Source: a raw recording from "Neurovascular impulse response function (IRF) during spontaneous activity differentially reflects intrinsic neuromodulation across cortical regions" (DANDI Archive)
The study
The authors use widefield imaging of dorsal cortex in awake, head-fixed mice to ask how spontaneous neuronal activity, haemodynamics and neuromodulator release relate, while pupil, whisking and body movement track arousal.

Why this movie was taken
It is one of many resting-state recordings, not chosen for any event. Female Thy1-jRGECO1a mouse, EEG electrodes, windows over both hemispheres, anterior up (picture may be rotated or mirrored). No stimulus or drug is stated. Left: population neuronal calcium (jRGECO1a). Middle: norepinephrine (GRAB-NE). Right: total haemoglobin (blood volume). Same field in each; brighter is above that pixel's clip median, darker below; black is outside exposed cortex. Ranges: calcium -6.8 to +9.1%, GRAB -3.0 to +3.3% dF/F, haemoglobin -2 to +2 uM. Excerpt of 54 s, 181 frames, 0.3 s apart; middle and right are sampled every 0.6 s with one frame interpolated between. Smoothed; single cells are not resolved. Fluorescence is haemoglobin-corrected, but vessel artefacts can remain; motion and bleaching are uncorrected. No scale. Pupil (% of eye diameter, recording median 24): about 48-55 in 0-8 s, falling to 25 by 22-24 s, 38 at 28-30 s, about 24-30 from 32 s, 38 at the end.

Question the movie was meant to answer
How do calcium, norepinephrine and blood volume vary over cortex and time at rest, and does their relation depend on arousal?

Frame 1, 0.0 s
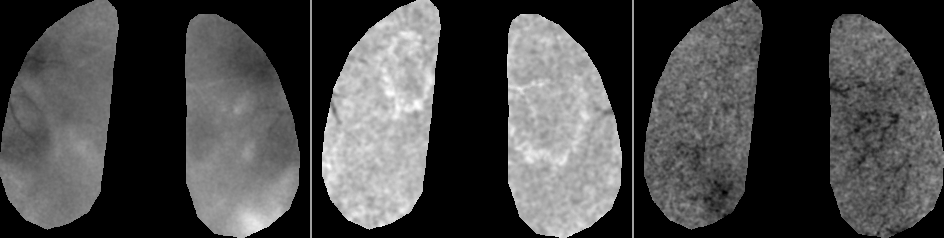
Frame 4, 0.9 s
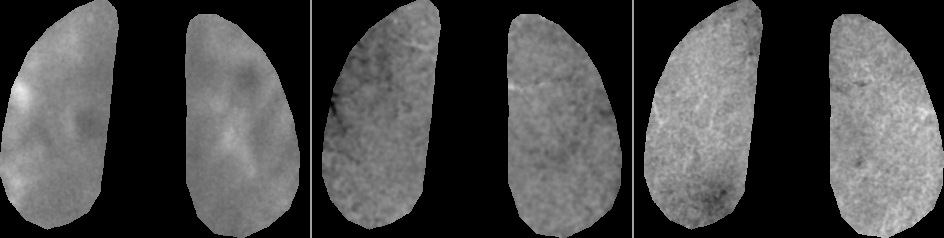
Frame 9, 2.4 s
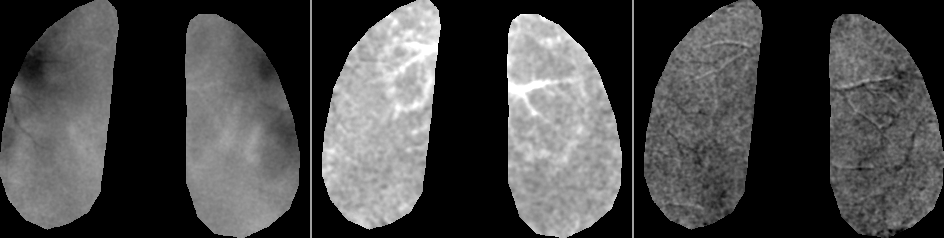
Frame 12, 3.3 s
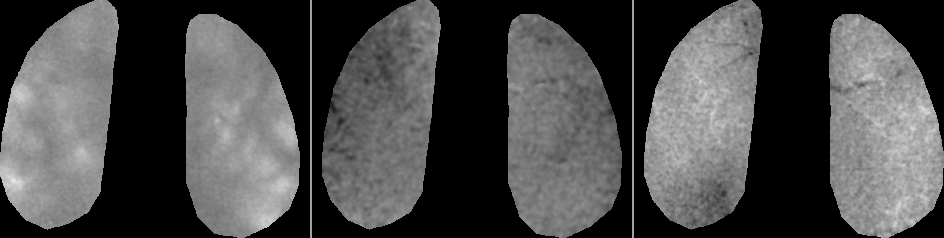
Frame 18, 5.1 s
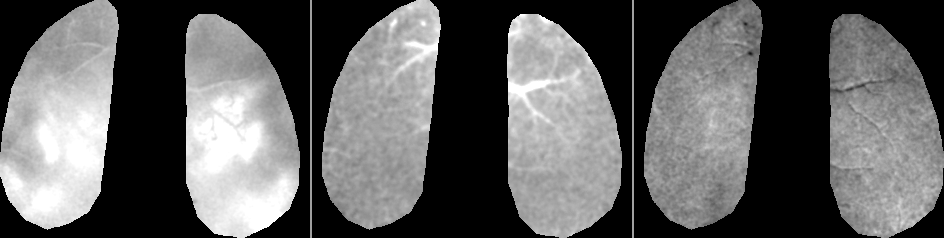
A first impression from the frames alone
Fixed rings swing more than the surrounding cortex, but only in some GRAB-NE swings, so they may separate sensor signal from artefact. Seen: the same ring outlines are bright at 0.0, 2.4, 30.6, 32.4, 41.4 and 49.2 s, and dark at 10.8, 24.6 and 47.7 s. They are weak or absent at 3.3, 5.1, 35.4 and 54.0 s, although the field is then clearly low or raised. Known: multiplicative absorption or illumination changes should cancel in dF/F whatever the expression level. A ring with more sensor relative to autofluorescence should therefore stand out only when the sensor itself changes. Inference: ring-positive swings could be real norepinephrine and ring-negative ones residual blood absorption or movement. A rival reading is that the rings are low-baseline pixels that exaggerate an additive light change; the ring contrast vanishing between 49.2 and 49.8 s suits that better than slow sensor unbinding.

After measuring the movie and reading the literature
Flickering rings in norepinephrine map: probably an artefact
Ring outlines that flicker in this mouse's norepinephrine map partly follow blood volume, show no link to pupil size in four of five cases, and sit elsewhere on the cortex in another recording of the same mouse, so they are more likely an optical effect of the window than true norepinephrine release, although the cause was not tested directly.

The first reader saw correctly. The norepinephrine panel holds a closed, beaded ring in each hemisphere that swings more than the cortex around it. Gain is about 1.3 on held-out data, the two rings move together (r = 0.92), and the same masks show little or no excess in calcium and haemoglobin. High fields without a ring are real at 4.8 and 54 s. Two of the four 'ring-absent' examples are overstated: ring contrast is present at 3.6 s, and at 35.4 s it is positive; 3.3 and 5.1 s are interpolated frames.

The proposed meaning does not hold up well, but the cause was not tested, because raw fluorescence, histology and full-rate data were unavailable. The strongest evidence is position. In another recording of the same mouse, with vessels aligned, the excess gain has left the original ring pixels (0.32/0.27 falls to 0.08/-0.02) and lies elsewhere, although the maps are stable within each recording. A fixed injection border would not do that. This rests on one mouse.

The second line is blood volume. Ring contrast opposes haemoglobin in five of five ring masks (three clips, two mice), also with the surround removed, and haemoglobin is simultaneous or one sample earlier. Adding haemoglobin improves cross-half prediction in five of five. In the main clip, high fields show a ring when haemoglobin is low (0.57/0.46) and not when it is high (0.06/-0.06). Pupil adds nothing in four of five.

Several results go the other way. Contrast still follows surround GRAB after haemoglobin is removed in five of five, and surround alone beats haemoglobin alone in four of five. In one mask, pupil keeps a partial correlation of 0.36 (p = 0.05). So haemoglobin is one contributor beside a shared gain, which could be optical or sensor-based.

Rings appear in two of five other movies. The three without a closed ring were judged by eye; an automatic detector also kept unringed patches in two of them, including the mutant-sensor mouse, with weaker held-out excess. Both ringed mice carry EEG electrodes and the other three are not described so; with two animals this is only a lead. No mutant mouse with a ring exists here, so the sensor's part is untested.

Ring pixels are 5-10% noisier than their surround, a hint of dimmer pixels exaggerating added light, but predicting less gain than seen. The authors' correction and dF/F division could create or enlarge the effect; interpolation could not.

I therefore favour, at about 0.65, an optical effect at a changeable structure under the glass. Spatially uneven blood contamination of GRAB signals is known (PMC12119086). What is new is a technical caution: mask such rings before interpreting fast norepinephrine swings.

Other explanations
1. Ring with more responsive sensor relative to autofluorescence, so ring-positive swings are real NE (about 0.15). For: contrast follows surround after HbT in 5 of 5; slow gain 1.17-1.50; in Thy1_332 slow contrast vs slow surround r = 0.97; pupil partial 0.36 in 1 of 5. Against: the ring relocates in the same mouse; slow HbT fits Thy1_332 too (-0.83); ring-negative raised swings near 5 s come with the largest pupil; pupil adds nothing in 4 of 5; contrast reverses within 0.6 s.
2. Low-baseline pixels exaggerate an additive light change (about 0.35; a possible mechanism of the best explanation). For: residual noise 5-10% higher in rings than surround in 5 of 5 masks, large vessels higher still. If shot-limited, light is about 9-17% lower, predicting gain of about 1.1-1.2. Against: observed gain is 1.26-1.38; noise may hold unremoved ring signal; raw F untested.
3. Common light-level or gap change raising GRAB and lowering apparent HbT together (about 0.3; overlaps the best explanation). For: near-zero-lag negative link in all 5 masks. Not separable here.
4. NE-driven vasoconstriction causes the negative HbT link (<0.1 for ring contrast). Against: HbT is simultaneous or earlier. 0.6 s sampling and aliasing limit this. Fast field GRAB-HbT r is negative in the three ringed clips (-0.42 to -0.66) but +0.51, +0.36 and -0.16 (mutant) in the three ring-free mice.
5. Lateral motion (about 0.1). Against: whole outlines change with one sign; accelerometer r = -0.26 to 0.26 over 5 masks. Those are 2-s means, so fast motion is untested.
Ranges overlap because 2 and 3 are mechanisms within the best explanation.

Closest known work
Nearest opened: PMC12119086 (passages). GFP signals show spatially heterogeneous haemodynamic occlusion in mouse cortex, and a large fraction of GRAB responses is explained by GFP. Same: blood-linked false sensor signal that varies in space. Different: no rings in the passages read.
PMC11177117 (opened, passages): a widefield system with 470/525/565 nm, jRGECO1a plus GRAB-ACh, neonatal transverse-sinus AAV for cortex-wide expression, curved glass windows, and haemoglobin correction using simulated pathlengths. It mentions uneven intensity from window curvature. Different: GRAB-ACh, no rings in the passages read; that this dataset used the same methods is inferred.
PMC7862556, PMC9500537, PMC8756486: search hits, not opened.
Left as new: only the description of ring outlines that relocate between recordings of one mouse, a technical caution.

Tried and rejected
- Fixed injection or expression border: not supported, since excess gain leaves the original ring pixels in the other recording. Expression spreading between sessions is not formally excluded; the order and date of the second session were not available.
- Calcium bleed-through: no excess gain in calcium in the main masks (0.88/0.98); across 5 masks 0.80-1.00.
- Surface vessels: no ring in HbT amplitude or HbT slope maps.
- Noise or clipping: split-half r about 1.0 (inflated by smoothing and shared surround), little clipping.
- Made by processing: interpolation cannot make the rings (native samples used), nor can median subtraction or smoothing, which treat all pixels alike. Interpolation did weaken the listed 3.3 and 5.1 s frames. The authors' haemoglobin correction and dF/F division could produce or enlarge them, and this is untested. Keeping one 10 Hz frame in six aliases heartbeat and breathing. A 54 s excerpt leaves few independent slow swings, so slow correlations are weak evidence.
- Sign flips of large veins were masked, not explained.

